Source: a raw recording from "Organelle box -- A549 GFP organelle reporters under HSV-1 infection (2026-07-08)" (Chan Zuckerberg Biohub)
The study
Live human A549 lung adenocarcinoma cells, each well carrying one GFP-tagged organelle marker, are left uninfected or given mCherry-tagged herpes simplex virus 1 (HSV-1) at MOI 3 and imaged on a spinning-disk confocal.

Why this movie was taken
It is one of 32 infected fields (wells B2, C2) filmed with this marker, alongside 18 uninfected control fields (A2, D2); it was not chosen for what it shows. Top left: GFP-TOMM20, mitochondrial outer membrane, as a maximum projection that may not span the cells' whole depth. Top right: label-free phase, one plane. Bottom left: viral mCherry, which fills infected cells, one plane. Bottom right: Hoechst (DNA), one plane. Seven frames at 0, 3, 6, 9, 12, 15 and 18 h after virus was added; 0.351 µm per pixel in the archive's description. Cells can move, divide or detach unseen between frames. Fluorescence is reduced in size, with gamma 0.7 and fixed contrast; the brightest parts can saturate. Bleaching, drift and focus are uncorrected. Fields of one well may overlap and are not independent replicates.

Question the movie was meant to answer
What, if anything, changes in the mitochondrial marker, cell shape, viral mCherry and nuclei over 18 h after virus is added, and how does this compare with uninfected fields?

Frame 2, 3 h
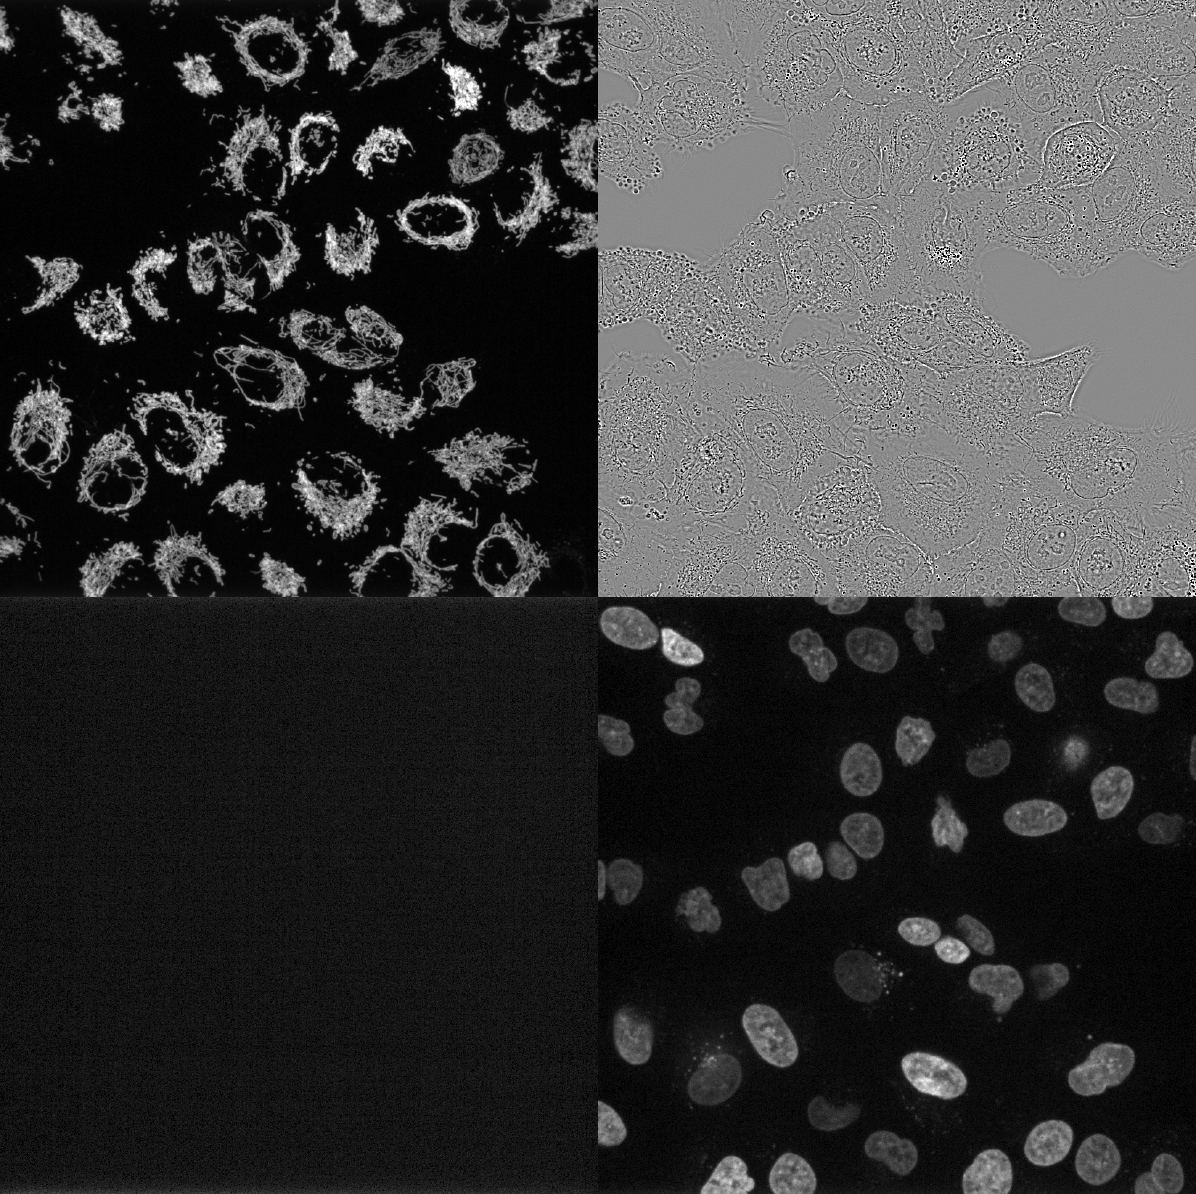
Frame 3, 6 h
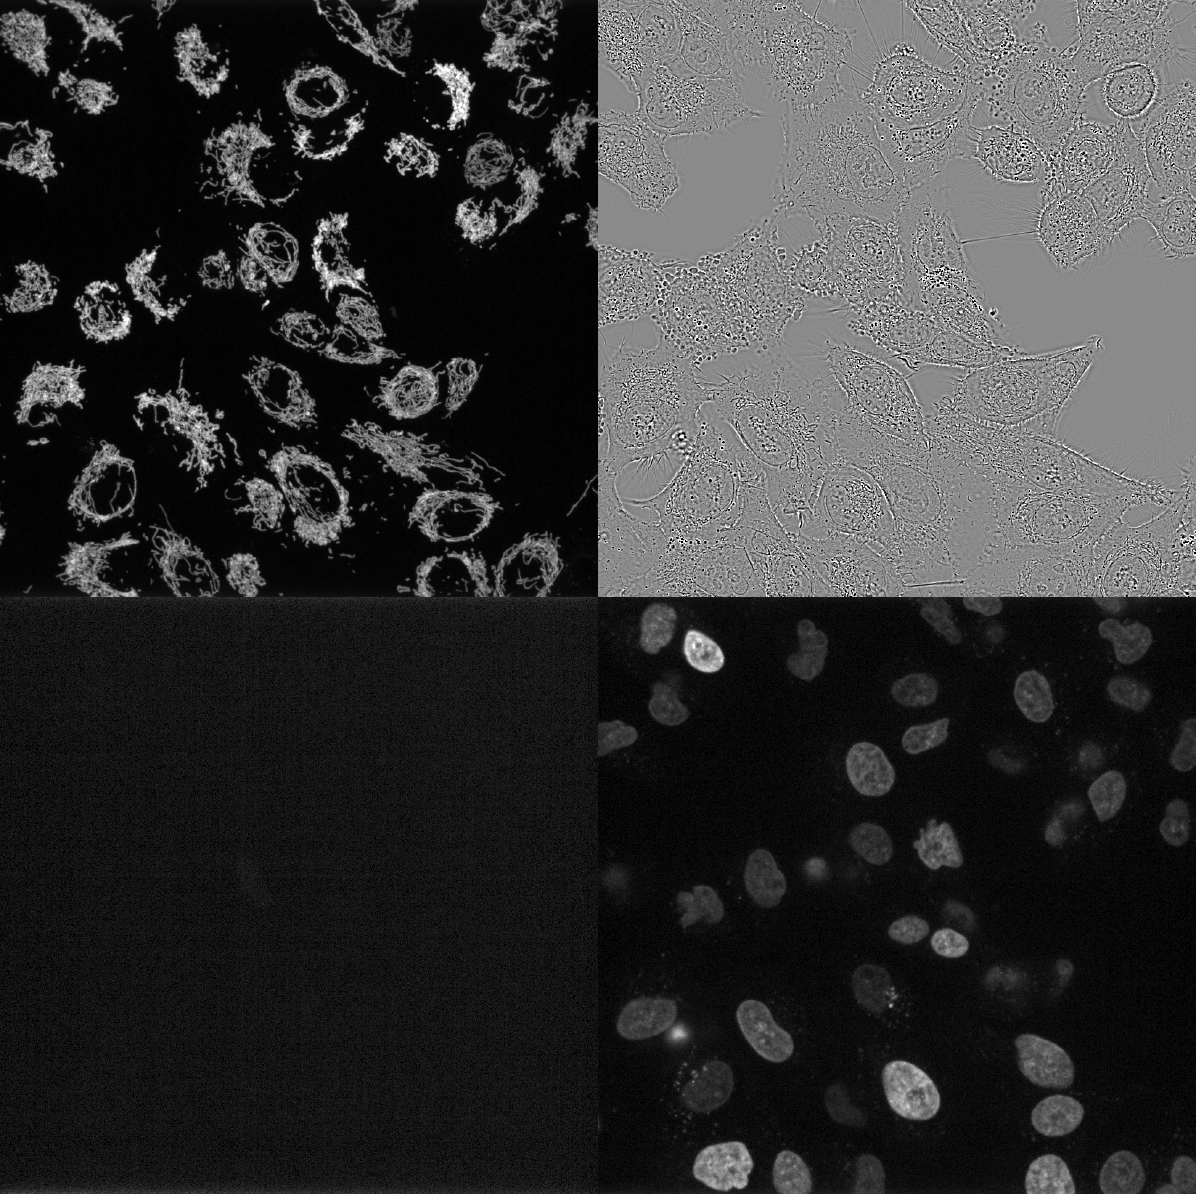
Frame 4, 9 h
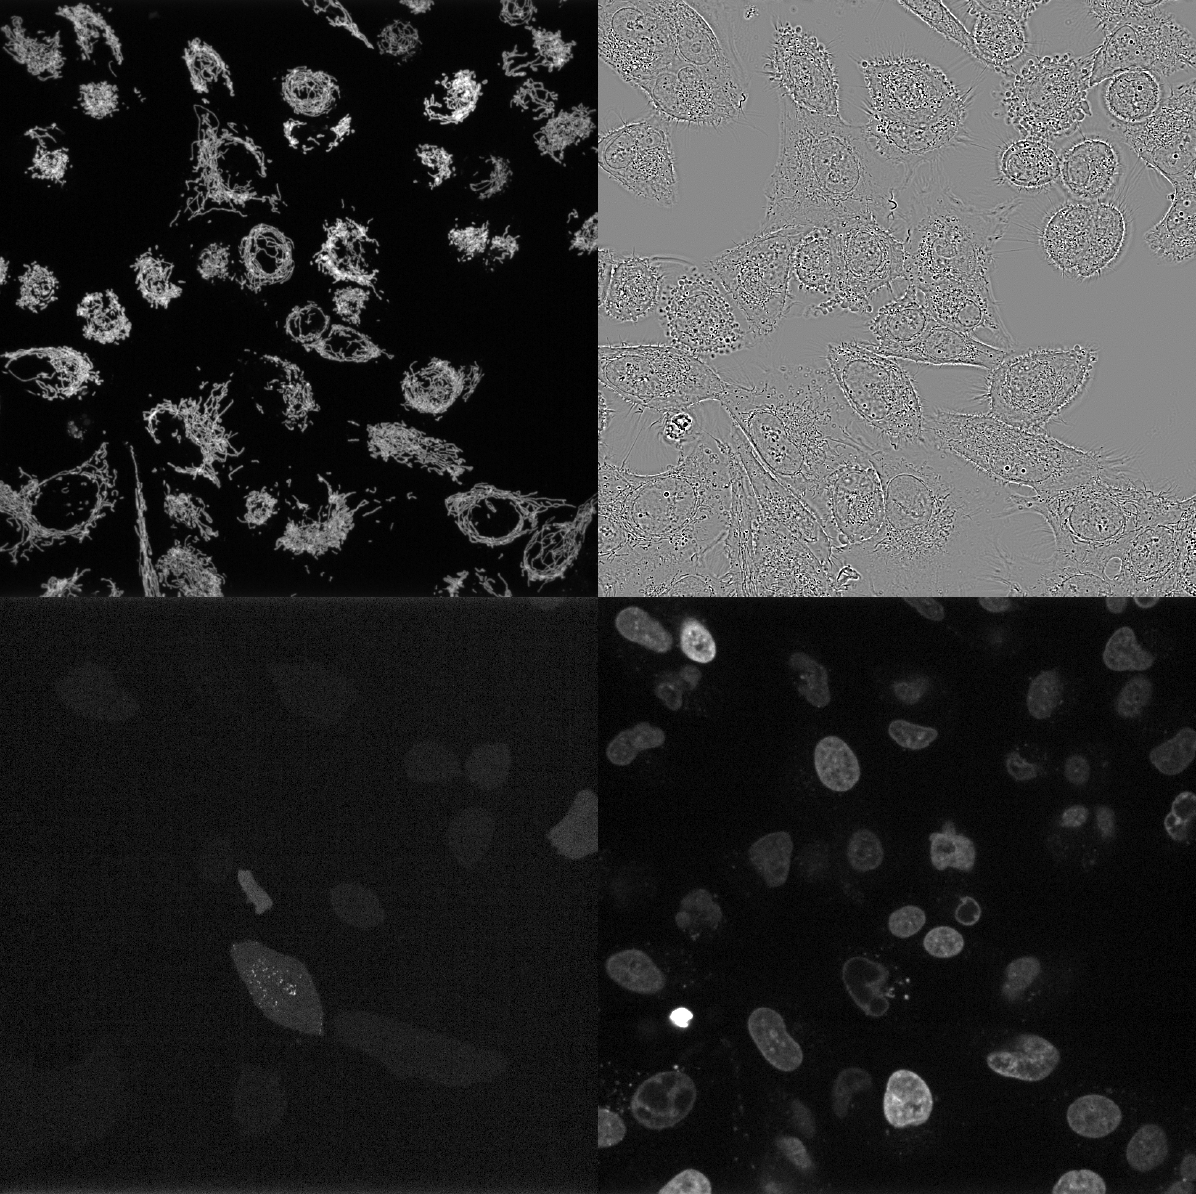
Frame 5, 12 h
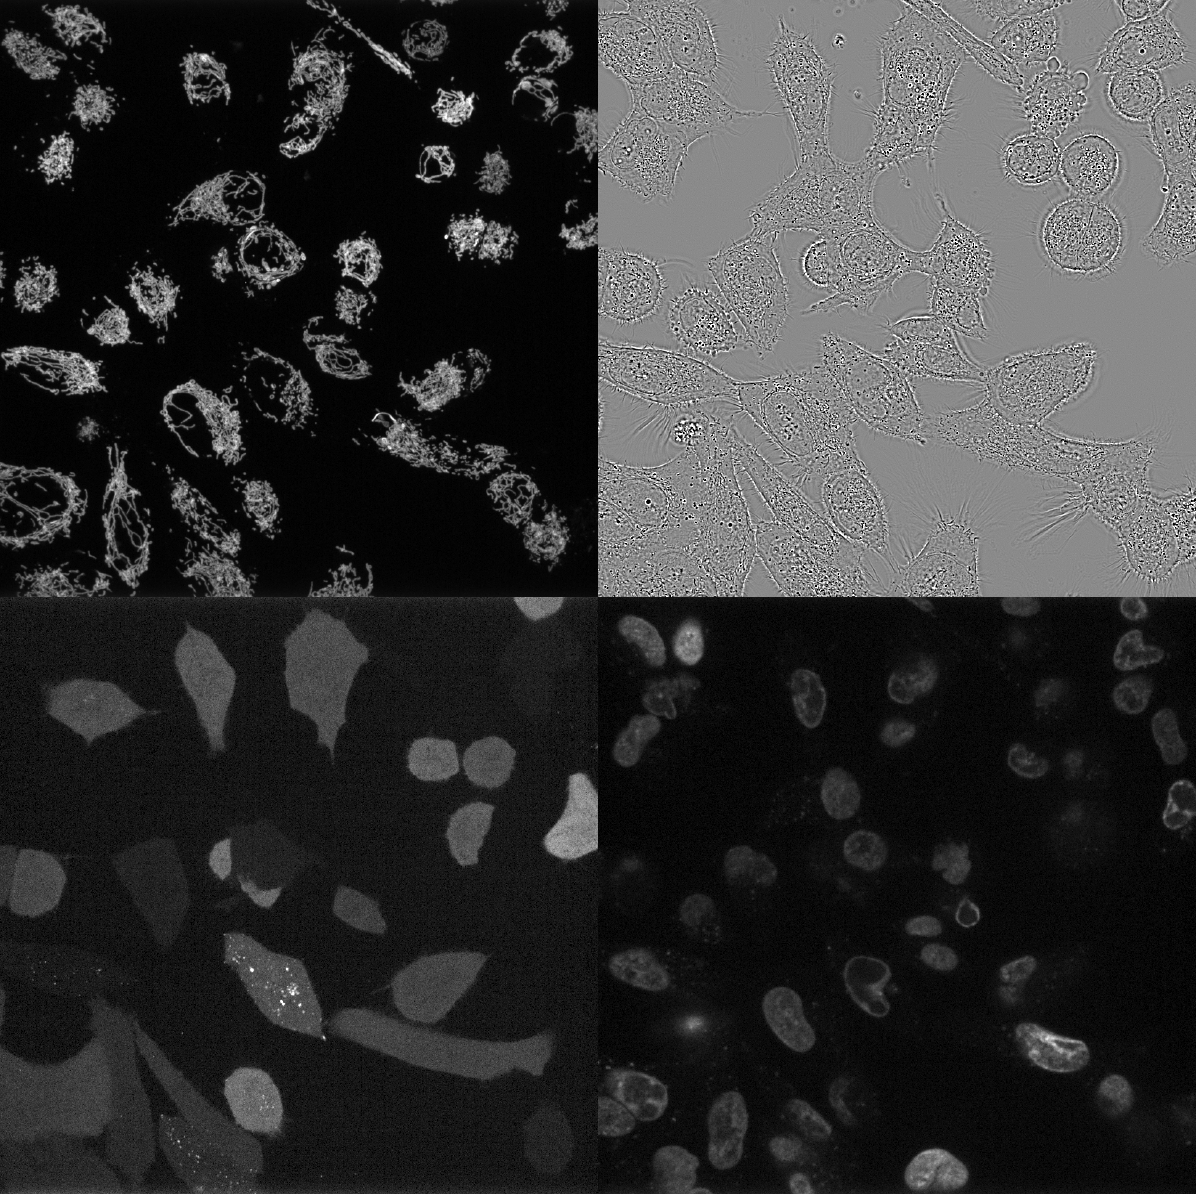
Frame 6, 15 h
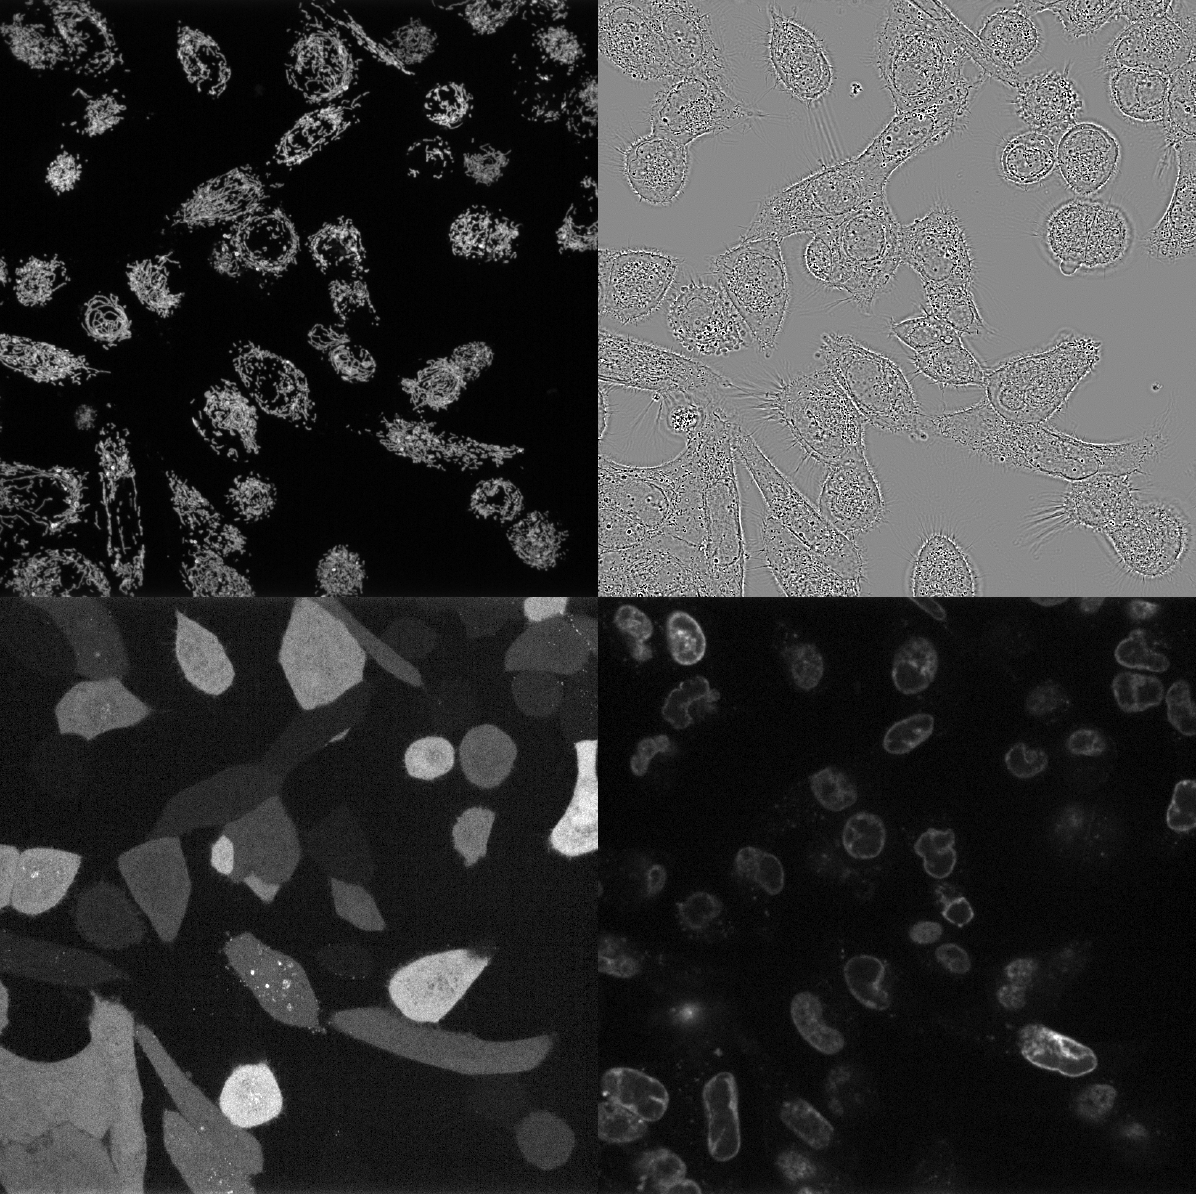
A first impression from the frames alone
Two-phase mitochondrial response: threads lengthen and loosen first, then shorten. Spread cells show longer, looser perinuclear threads at 3-9 h, before or as mCherry appears, and then shorter scattered pieces from 12 h. The notes' measurements show the short-piece fraction falling and then rising in three infected fields, whereas it only rises slowly in controls. The early phase and the late phase are each reported separately in other cells, but the reversal within one field, with the early phase largely preceding visible reporter, suggests two opposing controls. A stress-induced hyperfusion phase that later fails is one guess. Dimming TOMM20 and cell contraction could bias the length measure.

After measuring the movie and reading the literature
Herpes-infected cells' mitochondria lengthen, then shorten again
In four of four fields of lung cancer cells given herpes simplex virus, and none of four uninfected fields, mitochondria formed longer, sparser threads by 6 to 9 h and then partly returned to short pieces by 18 h; the first change is well supported cell by cell, the second only weakly.

Two limits come first. No test here measures fusion, fission or viral cause, and the late phase is weak when single cells are followed.

What is seen: in infected A549 fields, dense networks with scattered short pieces at 0 h give way to long, sparse threads around the nuclei by 6-9 h, and to beads and short pieces by 15-18 h. The control fields viewed stay dense with peripheral pieces. Free ends per 100 um of thread fall from 41-48 to 29-35 and return to 38-41 in 4 of 4 infected fields; 0 of 4 controls do this. These are 4 of 32 infected and 4 of 18 control fields, two wells per condition.

The early phase holds up. Ends fall in about 60 of 71 tracked infected cells from 0 to 6 h, against 32 of 77 control cells. Matching to controls on footprint and brightness leaves a gap of -12. Dimming does not produce it, blur works the other way, and equal-crowding zones show it. Contrary results: isolated objects do not lengthen, mean branch length gains only about 7-11% at 9 h, and a regression within infected cells alone removes the effect. Loss of small pieces may matter as much as true joining.

The late phase is a partial return. Field ends rise and branch length falls more than in any control from 9 to 18 h. But ends rise in about 47 of 68 tracked infected cells and 57 of 89 controls, and the matched gap is only +4. Infected fields never exceed controls in free ends or small pieces. Branch length drops below every control in the base setting and two of five variants only. The full reversal is seen in 19 of 30 infected cells and 20 of 49 controls.

Could processing have made this? A maximum projection merges crossing threads and may miss depth, so lost peripheral pieces could have moved out of range, and rounded cells show false crossings. That could produce much of the late branch shortening; it is less able to explain the early fall, where footprint is unchanged. Only the 3D stacks, not available here, can decide.

At 6 h 123 of 130 cells lack visible mCherry, yet ends are already low. Reporter lags viral genes (established knowledge), so this does not exclude viral causes; the 7 positive cells were not elongated, so inoculum or neighbour effects stay open.

Nearest in print is PMC11045090: elongation at 4-12 h, with later fragmentation stated from other work. PMC9262197 agrees early but finds elongation still at 16 h; PMC13585023 finds smaller networks at 16 h. New here is only the live measurement of both swings in the same fields. Reporter-aligned 3D imaging, a matrix-mixing fusion assay and mock and inactivated-virus arms would decide.

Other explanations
1. Dimming. Against: dimming 0-h images to 55% with noise leaves ends unchanged, and controls dim similarly. It lowers branch length slightly in 2 of 4 infected fields (3.38 to 3.22; 3.27 to 3.14), less than the late fall. The infected-only regression points towards brightness. 0.07.
2. Focus. Against: blur raises ends and small pieces, opposite to the early phase. It could feed the late rise in ends, but blur raises branch length, which fell. 0.05.
3. Decompaction or spreading only. Against: tracked footprint change is about 0 and crowding-matched ends fall. Main cause of early phase 0.12.
4. Loss of small peripheral pieces by retraction or movement out of the projected depth, not fusion. For: peripheral pieces visibly vanish; isolated-object length does not rise. Against: ends fall inside dense zones too, and long threads are seen. Main cause of early phase 0.3.
5. Rounding and projection explain the late phase. For: junction density rises 49-56 to 65-68, and branch length is cut at apparent crossings; tracked late rise is weak. Against: elongated flat cells also show dots. 0.35.
6. Inoculum, medium or well effect, or signalling from infected neighbours, rather than viral genes in that cell. For: begins by 3 h; mCherry-negative cells at 6-9 h are the most elongated and the 7 positive cells at 6 h are not. Against: all 146 infected-well cells measured at 18 h are mCherry-positive. 0.25 for the early phase.
7. Selective loss or tracking. Only part of the cells could be followed; field-level data include all cells. 0.05.

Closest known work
NEAREST: PMC11045090 (passages opened; PLoS Pathog 2024): HSV-1 gives thin, elongated, perinuclear mitochondria at 4-8 h by soft X-ray tomography; SBF-SEM length 2.0 um uninfected, 2.8 at 8 h, 2.9 at 12 h. Its Discussion, citing others, says mitochondria are fragmented later, after 18 h. Same: early elongation and, in words, the same order. Differs: separate samples rather than a live sequence, and still elongated at 12 h.
PMC9262197 (passages opened; PLoS Pathog 2022): U2OS, elongated and branched mitochondria early and late; the S4 Fig caption (confocal, MOI 3, 6 and 16 h) reports more elongated mitochondria at both. Same: early phase. Differs, and runs against generality of the late phase: no shortening at 16 h.
PMC8609356 (passages opened; mBio 2021): fragmentation in THP-1; cites UL12.5-linked hyperfusion in mouse cells. Same: late phase only.
PMC13585023 (opened; 2026 preprint): smaller network by MiNA at 16 h in hTERT-HEL; OPA1 cleavage, late MFN2 fall, fission proteins kept. Same: late phase, with a candidate mechanism. Differs: one time for morphology.
PMC7948757 and PMC9366835, passages opened: staged organelle relocation and contacts; no length time course in what I read.
LEFT AS NEW: only the live measurement of both swings in the same fields, in A549, with the turn between 9 and 12-15 h.

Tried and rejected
Dimming and blur simulation. Isolated unbranched object length: 1.6-2.0 um everywhere, no support for lengthening, though object number falls in infected fields (C2_7 417 to 252 by 12 h) and rises in controls. mCherry-binned ends: no consistent dose relation; at 9 h positive cells have more ends (32.7-35.0) than negative (29.9), and the 7 positives at 6 h about 43, which fits cells further on or cells that never elongated; not tracked to onset. Infected-only regression intercept (-1.1, +2.3) goes against the early effect; pooled model with an infected term gives -10.5 at 6 h, -12.6 at 9 h, +5.0 for 9-18 h. Sparse-zone late rise: withdrawn as support, since controls rise as much. 'Below baseline and every control' for late branch length: narrowed, as it fails in rel .35 and s 1.4. Overlap of C2_6 and C2_7: no shared offset found at 0 h. Straight GFP edge at 18 h coincides with the mCherry cell edge. Nuclear tracking is automatic and not hand-checked.

